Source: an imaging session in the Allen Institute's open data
# Motor cortex awaits a reward that its conditioned neuron hardly has to earn

For 46 minutes, one neuron in a mouse's motor cortex controlled a water spout. The mouse was rewarded on 239 of 248 trials and kept succeeding while the neuron's pull on the spout was weakened more than threefold. It looks like rapid learning. Yet the neuron did not burst more often, and it was no brighter during trials than between them. The whole imaged field slowly brightened, and that was enough to bring the water.

The session therefore shows something it was not designed to show: what the upper layers of motor cortex do while a nearly certain reward creeps closer. A quarter of the cells marked the start of each trial. A fifth ramped up as the spout approached and lost most of that ramp after the first quarter of an hour, though tissue movement may explain part of this. Cells that rose with licking at the dry spout fell away as it arrived and water came, although the tongue kept going.

## The circuit and the task

Layer 2/3 of motor cortex combines input from sensory cortex and thalamus and passes it to the deeper neurons that command movement. A brain-computer interface tests how flexible this layer is, by making reward depend on one chosen cell, the conditioned neuron. In published work on this task, mice raised that neuron's activity within tens of trials, more than its neighbours' activity, and brief bursts produced most of the spout's movement in the last second before reward (Daie and colleagues, 2026, preprint).

Here a three-month-old, water-restricted male mouse was imaged 150 µm deep in primary motor cortex, at 58 frames per second. The experimenter outlined 45 cells, of which 44 stayed in view. The mouse carried a Cas9 transgene, but the records name no gene edit, indicator or cell type, and do not give its earlier training. I treat the fluorescence as a calcium signal from cells of unknown class.

Each trial began with a 0.1 s tone. The spout, or port, then advanced at a speed set by how far the conditioned neuron's fluorescence exceeded a fixed threshold. If it covered 7 mm within 10 s, a lick released water. The next trial waited until the neuron's signal was briefly low, so pauses were usually about 4 s but reached 27 s. The port withdrew about 0.75 s before the next tone. Licks registered only on contact, over roughly the last 2 mm of travel.

Below, "early" means the first 78 trials (15 minutes) and "late" means 78 trials between minutes 31 and 45. Responses are percentages of a cell's running baseline, with standard errors across trials. A cell counts as responsive only if it beat time-shifted controls both before and after sideways brain movement was discounted. Shading in the figures is the standard error.

## 1. A field-wide brightening was enough to earn the rewards

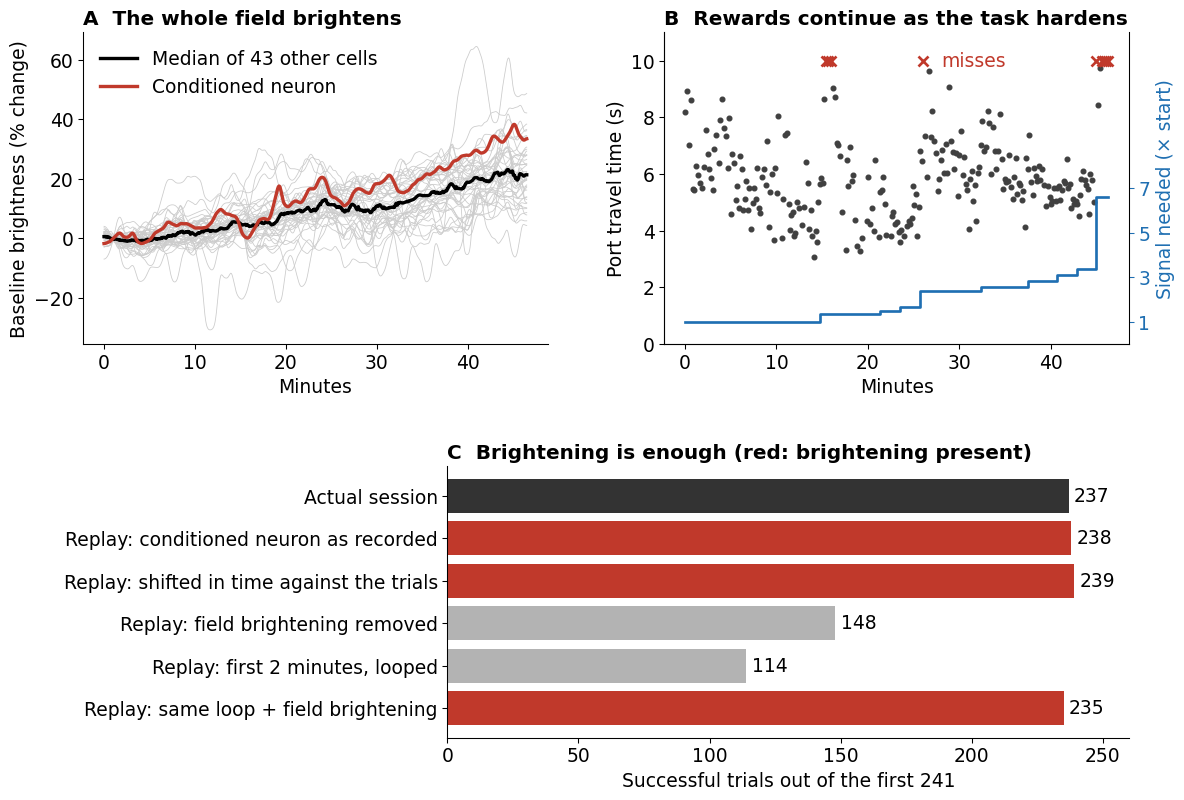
The port's travel time fell from a median of 6.3 s in the first 20 trials to 4.6 s in trials 59 to 78. The experimenter then raised the signal needed above threshold in eight steps, to 3.4 times its starting value. In total brightness, that asked for only 17% more. The mouse still succeeded on 237 of the first 241 trials. Only a final near-doubling defeated it, with five misses in seven trials.

Over the same period the conditioned neuron's baseline rose by 34%. The other 43 cells rose too, by a median of 22%, and six rose more than it did. This mattered because the threshold lay below the neuron's resting level: it was exceeded 86% of the time before the task had even begun. A one-third rise in brightness multiplied the margin above threshold almost fivefold.

Replaying fluorescence through the port's rule for those 241 trials shows what each ingredient was worth. The real trace gives 238 successes and reproduces the travel times (r = 0.91). With the field's brightening removed, it gives 148. The neuron's first two minutes, looped for the whole session, give 114. The same loop, scaled only by the brightening of the other cells, gives 235. A neuron that learned nothing would have collected almost every reward, though more slowly, in 7.5 s against the real 5.7 s in late trials. Most neighbours would have served too: matched for starting brightness, 30 of 43 succeed on at least 90% of trials.

The cause of the brightening is unknown. Frame-to-frame noise grew with it, as expected if more light was being collected, and the microscope's noisy estimate of depth showed no net drift. A gradual optical change is my first guess. A widespread rise in resting calcium or steady firing would look the same.

## 2. The conditioned neuron did not time its activity to the task

A cell under deliberate control should work when work pays. This one was as bright in each trial as in the following pause (a difference of −0.2 ± 0.3%). Sliding its trace 3 to 30 s against the trials cost nothing: the replays gave 237 to 241 successes. Its transients larger than 20% came 3.6 times a minute early and 2.6 times late. The last second of travel covered 16% of the distance, close to the 18% expected of a steady glide and unlike the published final burst.

Nor did the neuron answer the changes in difficulty. In the minute after each of the eight steps, it changed by −1.2 ± 0.9% relative to the field.

One result leaves room for learning. With the field's brightening removed, about 40% of the early speed-up remains, because this neuron brightened faster than most. It may have raised its steady firing a little, although its total rise lay within its neighbours' range. My guess is that it changed so little because there were hardly any failures to learn from. The first 83 trials all succeeded.

## 3. A quarter of the cells marked the start of the trial

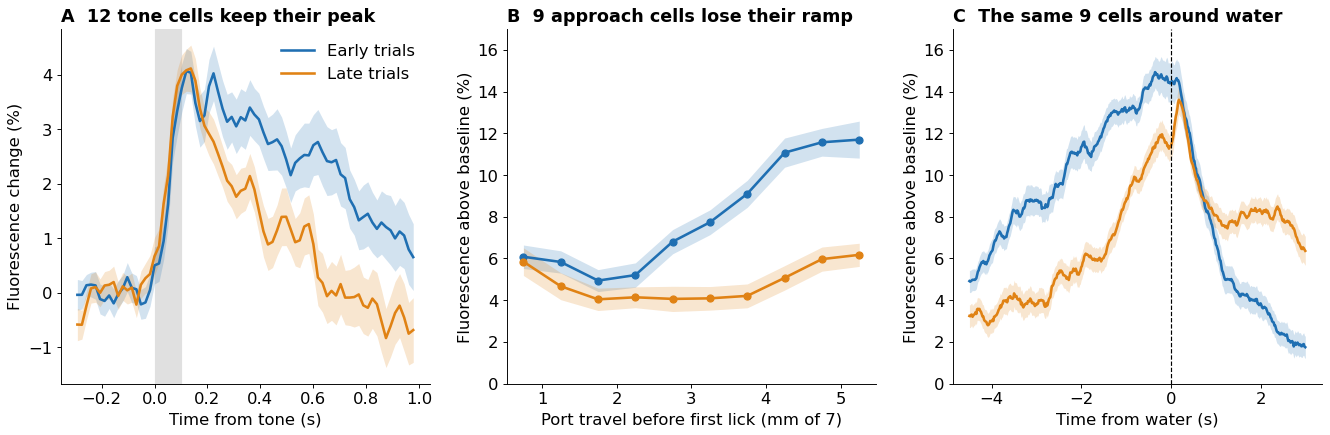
Twelve of the 44 cells rose within 0.3 s of the tone, and none fell (panel A). The pattern across cells repeated between odd and even trials (r = 0.94) and was unrelated to each cell's sensitivity to sideways movement. The two strongest cells peaked at 11% and 7%, and reached half height in roughly 60 to 80 ms. The conditioned neuron joined in weakly, at 1.9%. The response is probably too quick to follow from licking, although the port was out of reach and licks into the air would have gone unseen.

The initial response lasted through the session, averaging 3.5 ± 0.4% early and 3.1 ± 0.3% late. Its tail looks smaller in late trials, but mainly because the cells started higher, 6.2% above baseline against 4.7% early. Between 0.5 and 1 s after the tone they sat at nearly the same level, 6.8% early and 6.5% late.

In other work, an auditory go cue reaches motor cortex quickly by way of the midbrain and thalamus (Inagaki and colleagues, 2022). Such an alerting input would fit a fast rise that barely habituates. The port starts moving with the tone, however, so its noise or a small startle could contribute.

## 4. Nine cells ramped as the port approached, then largely stopped

In early trials, nine cells began to climb once the port had covered about 2.5 mm, some two seconds before the tongue first touched it (panel B). Five were also tone cells. From the start of the trial to the second before licking, they gained 6.2 ± 0.7%, while the other 35 cells averaged 0.1%. Port position predicted their activity in held-out trials better than time since the tone did (18% against 8% of variance), though that difference was not secure (p = 0.07).

In late trials the ramp was only 1.7 ± 0.8%, and it had shrunk in all nine cells. This is not an effect of picking the best early responders: cells chosen on half of the early trials ramped by 5 to 7% in the other half. The cells had not become unresponsive either. By the time of water they still made about three quarters of their early climb (panel C). They now rose later, and stayed more active after the water.

The mouse changed in the same direction. Its first lick led the water by 1.3 s early and 0.9 s late, and licks after each drop fell from 10.3 to 6.0. It touched the port before time ran out on all four mid-session misses, but on none of the last five. Mice are known to pass from over-eager to sated within a session (Berditchevskaia and colleagues, 2016). My guess is that the ramp reflects readiness to lick, or licks that fell short, driven by the sight or feel of the port and scaled by thirst. Against simple satiety, the ramp had already fallen to 1.4% in the middle third, which opened with the first increase in difficulty and the first misses.

Movement is a serious rival. Uninstructed movements shape activity across the mouse brain (Wang and colleagues, 2025), and posture was not measured here. Removing sideways brain movement left the ramp intact. But the estimated imaging depth shifted by 2.6 µm during early ramps and predicted the cells' signal better than port position did. Allowing for it cut the ramp's slope by up to half. The depth shift also vanished after the early trials, just when the ramp faded. In favour of real firing, each cell's own fast fluctuations, those not shared with its neighbours, grew along the ramp in most of the nine cells, typically almost doubling. The ramp is probably partly neural, but both its size and its fading are uncertain.

## 5. Cells that rose with dry licking fell as the port arrived and water came

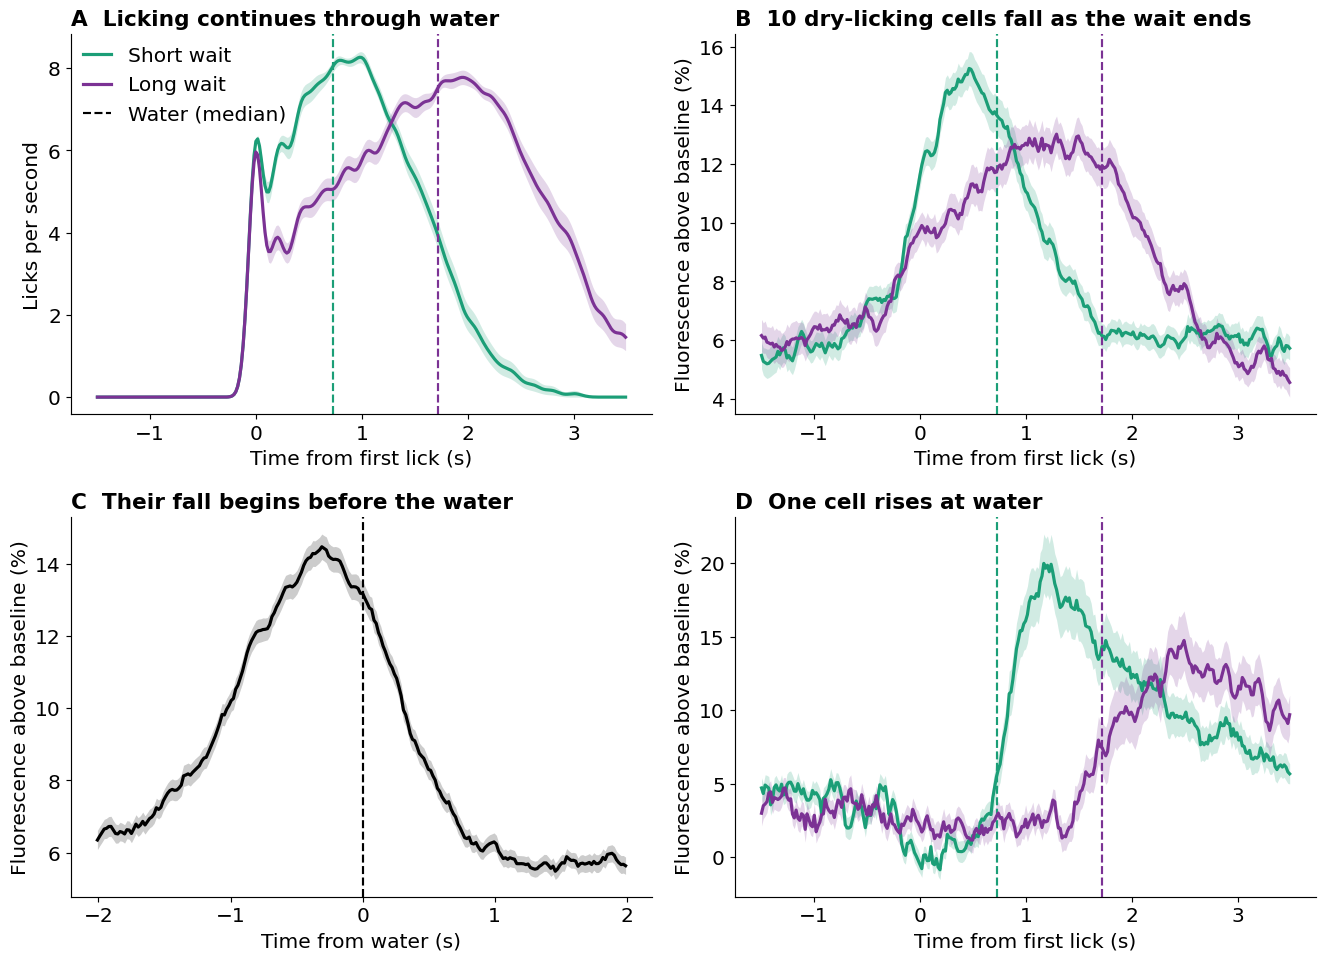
On 99% of rewarded trials the mouse began licking before the port had finished its journey. Ten cells rose during this dry licking, the strongest by 16%. Four of them were approach cells. Nine of the ten fell within about half a second of water, even though licking continued, at 6.9 contacts per second before and 8.0 after. Across the field, 11 cells fell at water and only a few rose. Five to seven cells dimmed during dry licking, perhaps mechanically, since the pattern across the field followed each cell's sensitivity to sideways movement (a correlation of 0.7 in size).

The variable wait shows that the fall is not mere fatigue. On 72 trials water came about 0.7 s after the first lick, and on 60 trials about 1.7 s after it. At 1.3 s into the bout the tongue was moving at similar rates, 6.8 and 6.3 licks per second (panel A). With sideways movement discounted, the ten cells had dropped by 5.7 ± 0.6% since the start of the bout if water had come, and climbed 2.7 ± 0.8% if it had not (panel B). Half of that contrast arose because they started higher on short waits, when the port was already nearer. On three of the four mid-session misses, with no water at all, they were still high two seconds into the bout.

Water cannot be what starts the fall, however. The group crested 0.3 s before the valve opened, with the port about 0.3 mm from the end, and its decline then steepened after the water (panel C).

One cell did wait for the water (panel D). It stayed flat through dry licking, then reached half its peak about 0.15 s after water, rising on 91% of the trials tested. At 1.3 s into the bout it had gained 18 ± 2% with water and 1 ± 1% without. Most other cells that rose at water, the conditioned neuron among them, were recovering from a dip.

These cells therefore distinguish trying to get water from drinking it, at nearly the same lick rate. Neurons engaged by consumption are known in rat frontal cortex (Horst and Laubach, 2013). Here, the early crest suggests that the ten cells follow the effort of reaching for a distant spout, which eases as it arrives. Touch or taste from the mouth may then finish the decline, perhaps through local inhibition. The port stops and the valve opens at nearly the same moment, so neither response need be to the water itself.

## 6. The most dramatic "plasticity" was the brain moving

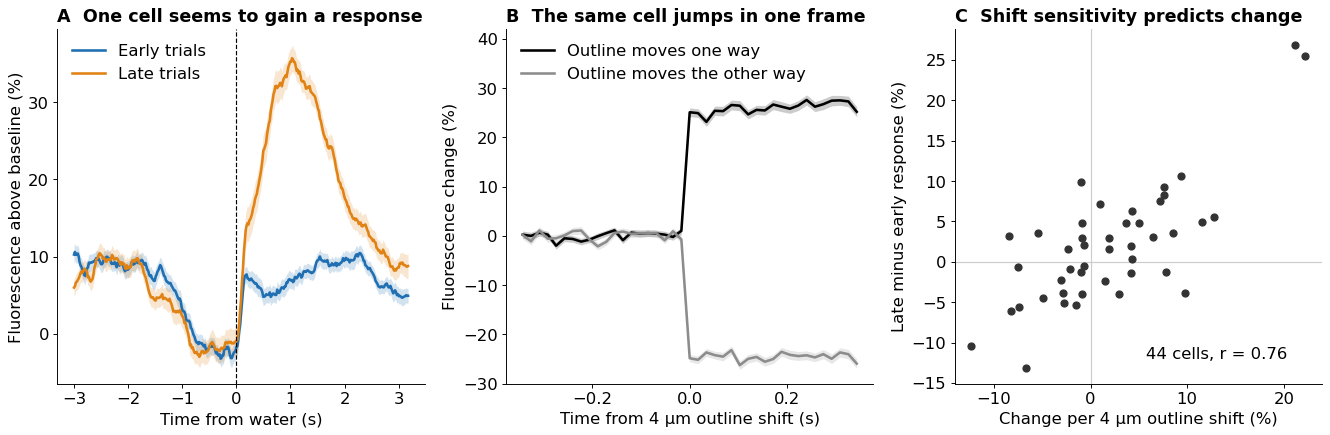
Between early and late trials, 25 of the 44 cells changed their signal in the second or so after water. Two went from no response to responses of 22% and 25%, as though they had become reward cells.

These two changes were mostly mechanical. The tissue slid sideways during licking, by a registered 0.8 µm early and 4.8 µm late. The microscope moved the cell outlines to follow it, but only once a second, so outline and cell were often out of register. Those corrections also reveal each cell's sensitivity to displacement. When the outlines moved by 4 µm, the two apparent reward cells jumped by more than 20% within one 17 ms frame, up or down according to the direction. Calcium signals do not fall that fast.

Across cells, this sensitivity, measured away from licking, predicted the apparent plasticity (r = 0.76, or about 0.5 without those two). Discounting sideways movement cut the two cells' change to 5% and 7%. Yet 14 of the 25 cells still changed, by up to 12%, including four approach cells that stayed active after water. These changes may be neural, but the estimated depth also swung by about 10 µm around early rewards and hardly at all around late ones.

Movement probably entered the control loop too. The conditioned neuron dimmed by 3.1 ± 0.3% when licking began, and the drive to the port fell by about 12%. Re-centring its outline, in either direction, typically restored 2.5%, so displacement could explain most of the dip. By licking early, the mouse appears to have slightly delayed its own reward.

## 7. About a third of the cells showed no secure link to the task

Between 14 and 18 cells, depending on the time windows, had no secure response to the tone, the approach, dry licking, water, the end of licking or the port's withdrawal. Most were not silent: nearly nine in ten produced at least six transients larger than 30% in the first 15 minutes. They may follow movements that the task did not constrain. Several had changes of 3 to 5% that could not be separated from noise or tissue movement. The end of licking itself recruited little, with only two cells rising, by 4 to 6%.

Three cells in the field lived on another timescale. They made almost no large transients, but their brightness wandered over a range of 40 to 50%, in swells lasting minutes. Their slow variation was about three times that of the typical cell, and they did not move together (correlations of 0.3 or less in size). One partly followed the tissue's position. The other two could be steadily firing interneurons, glia or unhealthy neurons, and this recording cannot tell which. Such wandering matters for an interface, because a fixed threshold reads it as effort.

## What this session adds

In this one mouse, superficial motor cortex divided a nearly automatic reward into stages: a fast signal at the start, a build-up during the approach, activity during dry licking, and a fall as the port arrived and drinking began. The initial signal and the fall persisted, while the build-up, the least secure of the four, faded. The cells were picked by hand, their positions were not available, and their signals include surrounding tissue, so the fractions describe this sample and say nothing about spatial layout.

The session does not contradict the evidence that mice can learn to drive a single neuron. It shows a circuit that was scarcely asked to, because its conditioned neuron met the rising demands largely by brightening along with its neighbours.

